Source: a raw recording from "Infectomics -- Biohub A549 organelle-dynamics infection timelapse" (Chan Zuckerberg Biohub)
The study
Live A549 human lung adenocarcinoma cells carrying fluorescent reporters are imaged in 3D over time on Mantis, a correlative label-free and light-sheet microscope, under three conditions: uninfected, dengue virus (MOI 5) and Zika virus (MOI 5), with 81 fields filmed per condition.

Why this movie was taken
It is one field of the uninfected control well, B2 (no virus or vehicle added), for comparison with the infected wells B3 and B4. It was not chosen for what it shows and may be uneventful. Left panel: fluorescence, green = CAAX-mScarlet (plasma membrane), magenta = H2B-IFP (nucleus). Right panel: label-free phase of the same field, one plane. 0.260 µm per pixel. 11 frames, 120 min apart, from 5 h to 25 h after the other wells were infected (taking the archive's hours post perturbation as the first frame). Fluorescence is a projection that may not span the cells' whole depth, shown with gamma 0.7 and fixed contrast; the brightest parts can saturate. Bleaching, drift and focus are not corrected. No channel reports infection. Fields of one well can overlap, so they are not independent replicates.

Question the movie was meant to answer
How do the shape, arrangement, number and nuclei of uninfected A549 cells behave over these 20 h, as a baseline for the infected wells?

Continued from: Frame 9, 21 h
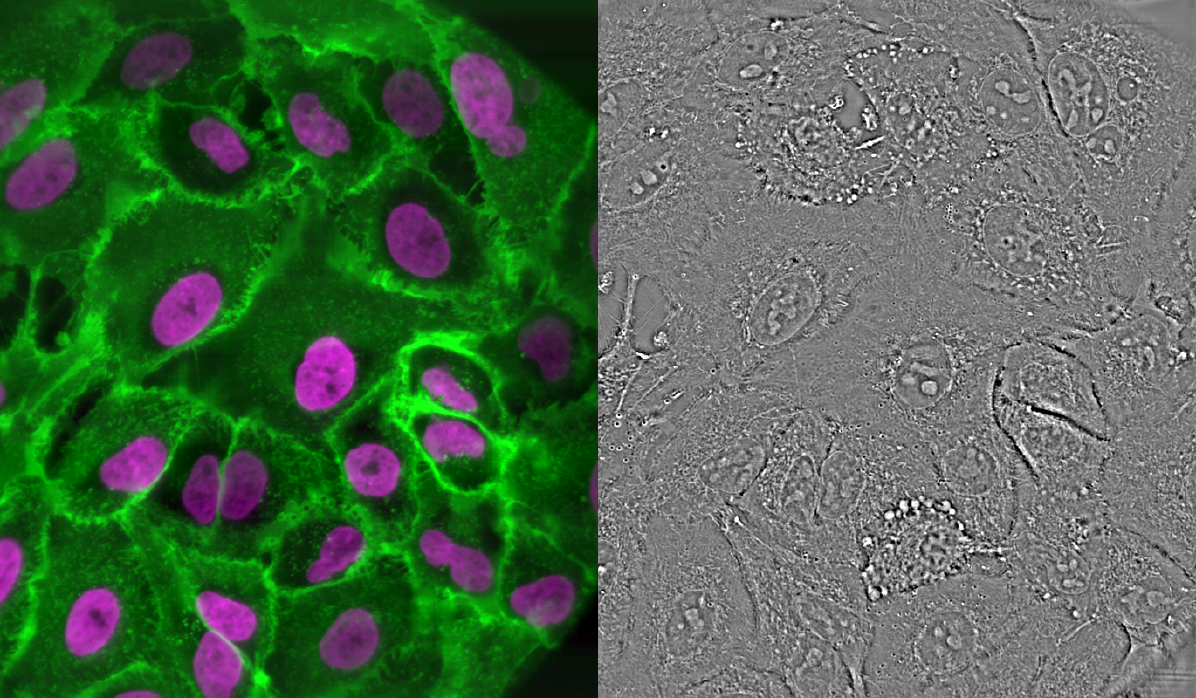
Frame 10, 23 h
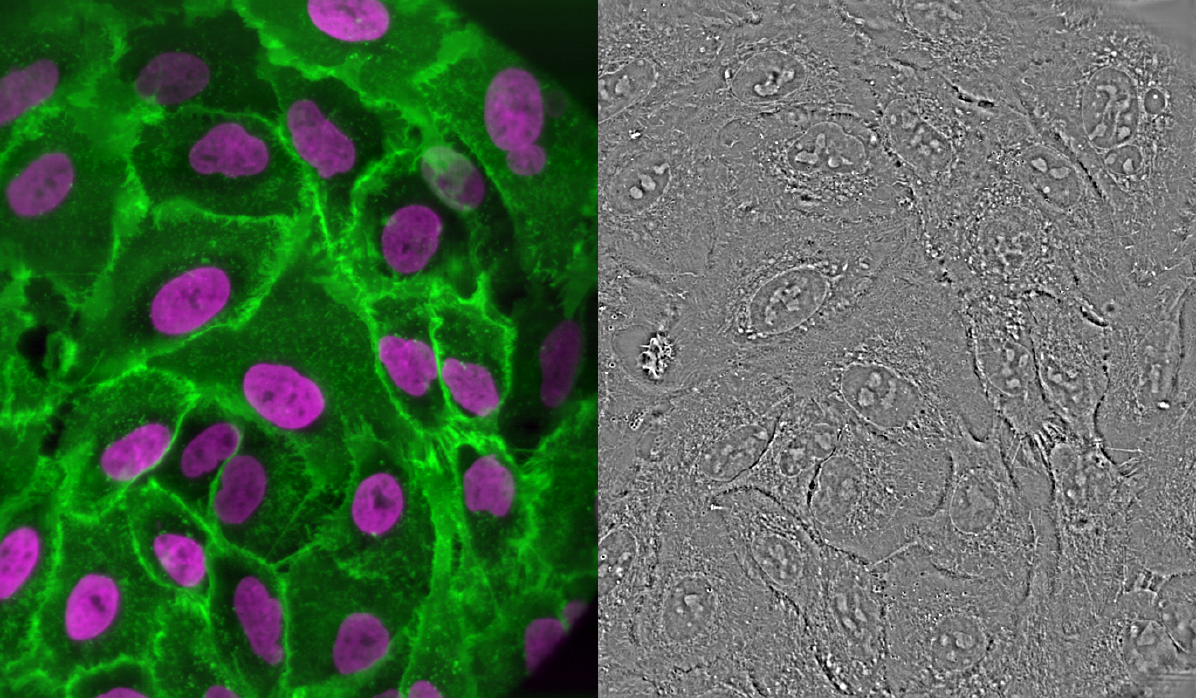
The recent divisions are completing normal mitotic exit. The upper daughters have flattened and sealed the gap between them, and phase shows nucleoli in larger nuclei as the crowded vesicles thin out. The right-hand daughters have swung from stacked to side by side and widened, still sharing a straight CAAX-rich border. The compact cell with vesicles or blebs is no longer rounded and left no obvious remains in place, which favours respreading over death, though movement makes its nucleus hard to match.

Migration continues to rearrange the crowded sheet. The older lower daughters have slid into a diagonal, and both nuclei are indented along the curved border between them, so nuclear shape here changes back and forth as contacts shift. On the upper right, a nucleus has moved toward its neighbour, with CAAX signal across it; an overlapping lamella or membrane fold probably explains this in projection, since phase shows the nucleus intact.

The left gap has shrunk but not closed. A compact granular body at its margin lacks H2B and is outlined by curled, CAAX-rich membrane continuous with the adjoining cell edge, so it is most likely a lamellipodial ruffle of a cell advancing into the gap, not a dying cell. The extra H2B bodies persist.

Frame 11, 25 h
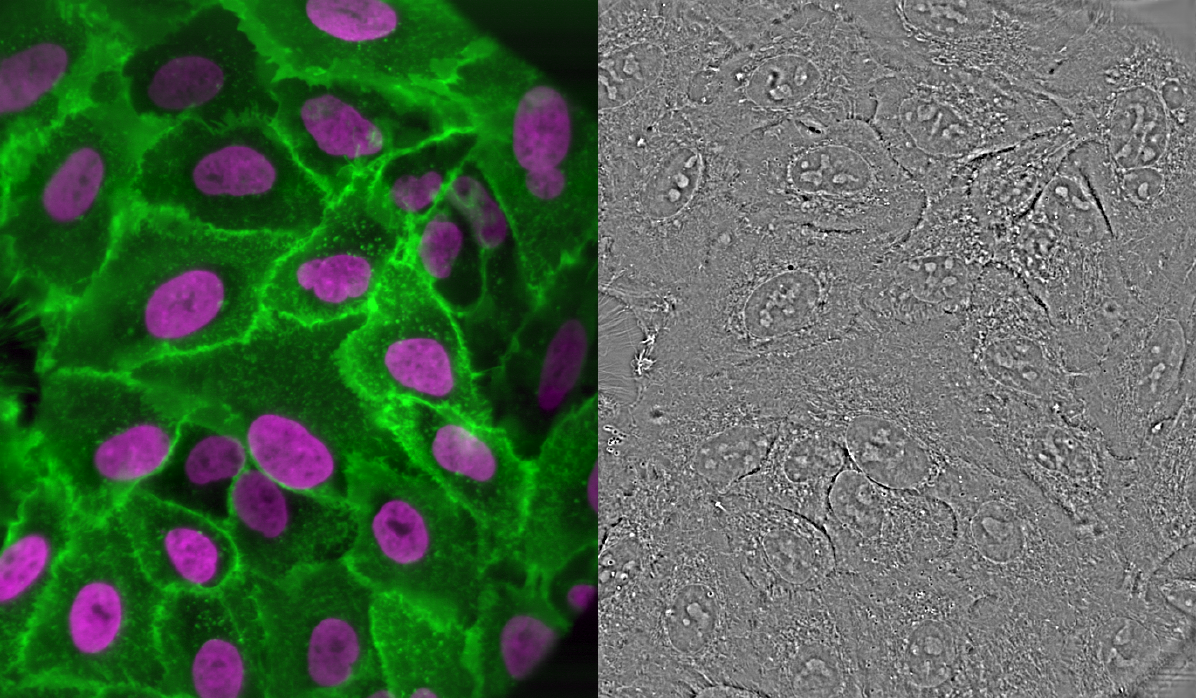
The crowded sheet is still trading neighbours, and recent sisters may be drifting apart. The right-hand daughters have probably separated: a lobed nucleus resembling the left sister's now lies about 30 µm up and to the left of the nearest candidate sister, in its own outlined cell, while the other cell has spread with a broad, CAAX-rich leading edge. The nuclei were about 17 µm apart at 23 h. Two hours leaves this match uncertain, because a third recent daughter lies close by. The fringed band below them has dispersed, consistent with overlapping, ruffling lamellae being remodelled.

Just above, two small nuclei lie near where one larger nucleus lay, amid vesicle-crowded cytoplasm and new sharp borders. Their H2B adds up to nearly that of the lost nucleus, so another division between frames is likely. The neighbour's nucleus beside them has been drawn into a narrow, bent shape.

The large central nucleus has moved against the older lower daughters, with a curved CAAX-rich border between them, but those sisters are still adjacent. The small extra nucleus touching the large one persists 20 h after the abnormal mitosis, phase still shows the detached body beside it, and their cell survives. Without virus, then, this field shows crowding, division and occasional missegregation, but no clear death.

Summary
Uninfected A549 cells grew here from a subconfluent patch into a crowded sheet through migration, spreading and division. At 5 h most cells were flat and in interphase with free edges, while a sister pair was finishing mitosis and a third rounded cell sat at the lower edge; by 7 h these had flattened with decondensed chromatin. Another mitosis, seen at 5 h, probably failed: its two halves became one outline by 9 h, with a large nucleus and extra H2B bodies.

From 9 to 17 h cells extended and withdrew lamellae, left retraction fibres and spread across gaps. Neighbours crawled in from outside the field. Divisions, mostly falling between frames, probably added cells at 17–19 h, at 19–21 h (three) and at 23–25 h; in the last four, the daughters' H2B roughly adds up to the parent's. As crowding rose, CAAX-mScarlet outlined sharper cell-cell borders, and some nuclei became indented and later recovered. By 25 h nearly all the open substrate was covered, apart from a gap at the left edge, and cells were still changing neighbours.

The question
The movie answers this partly. Shape and arrangement are clear: cells pass from spread and free-edged (5–11 h) to closely packed and polygonal (21–25 h), with continuing rearrangement. Visible nuclei roughly double, from about 15 at 5 h to the high twenties at 25 h, but cells cross the field edges, so this is not a proliferation rate. Nuclei mostly stay smooth and oval with visible nucleoli; lobed and notched forms and extra small nuclei also occur without virus, so these alone cannot indicate infection. No clear death appears, although the rounded bodies at 17 h, with little H2B in the projection, leave some doubt. H2B also dims over the film in cells that do not divide, so its brightness is a poor readout across time. One field at two-hour intervals cannot give division, death or missegregation frequencies, or any viral effect.

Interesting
1. One cell survives an abnormal mitosis, keeping a small second nucleus, about 10 µm across with 15–18% of its H2B, from 9 to 25 h, plus a fainter micronucleus-like body. Phase shows nucleolus-like structure in the larger one from 11 h. Lasting missegregation is fairly certain. Furrow regression is likely, because the cell's total H2B does not fall between 7 and 11 h, but a sister nearly without chromatin could have left. Imaging every few minutes and lamin B1, cGAS and centromere staining would test this. Innate signalling matters for infection readouts, but whether micronuclei themselves drive cGAS is disputed: one single-cell reporter study found activation rare and not driven by cGAS enrichment on micronuclei [PMC13561860], and another route runs through double-stranded RNA and MAVS [PMC12161462].

2. The lower sisters stay adjacent for 20 h, whereas the right-hand pair may separate within four. Crowding or adhesion may hold sisters together, or a midbody may persist. The long pairing is fairly secure, its cause unknown; the separation rests on one uncertain match. E-cadherin and midbody markers, with tracking at different densities, would help.

3. Two nuclear indentations seen at 19 h are gone by 21 h after neighbours change shape, and the older sisters' nuclei are indented again at 23 h. Reversible compression is plausible, but rotation could mimic it, and one cell keeps a notched nucleus from 5 h, before crowding. Volumetric imaging, laser ablation of a neighbour or myosin inhibition would distinguish these.

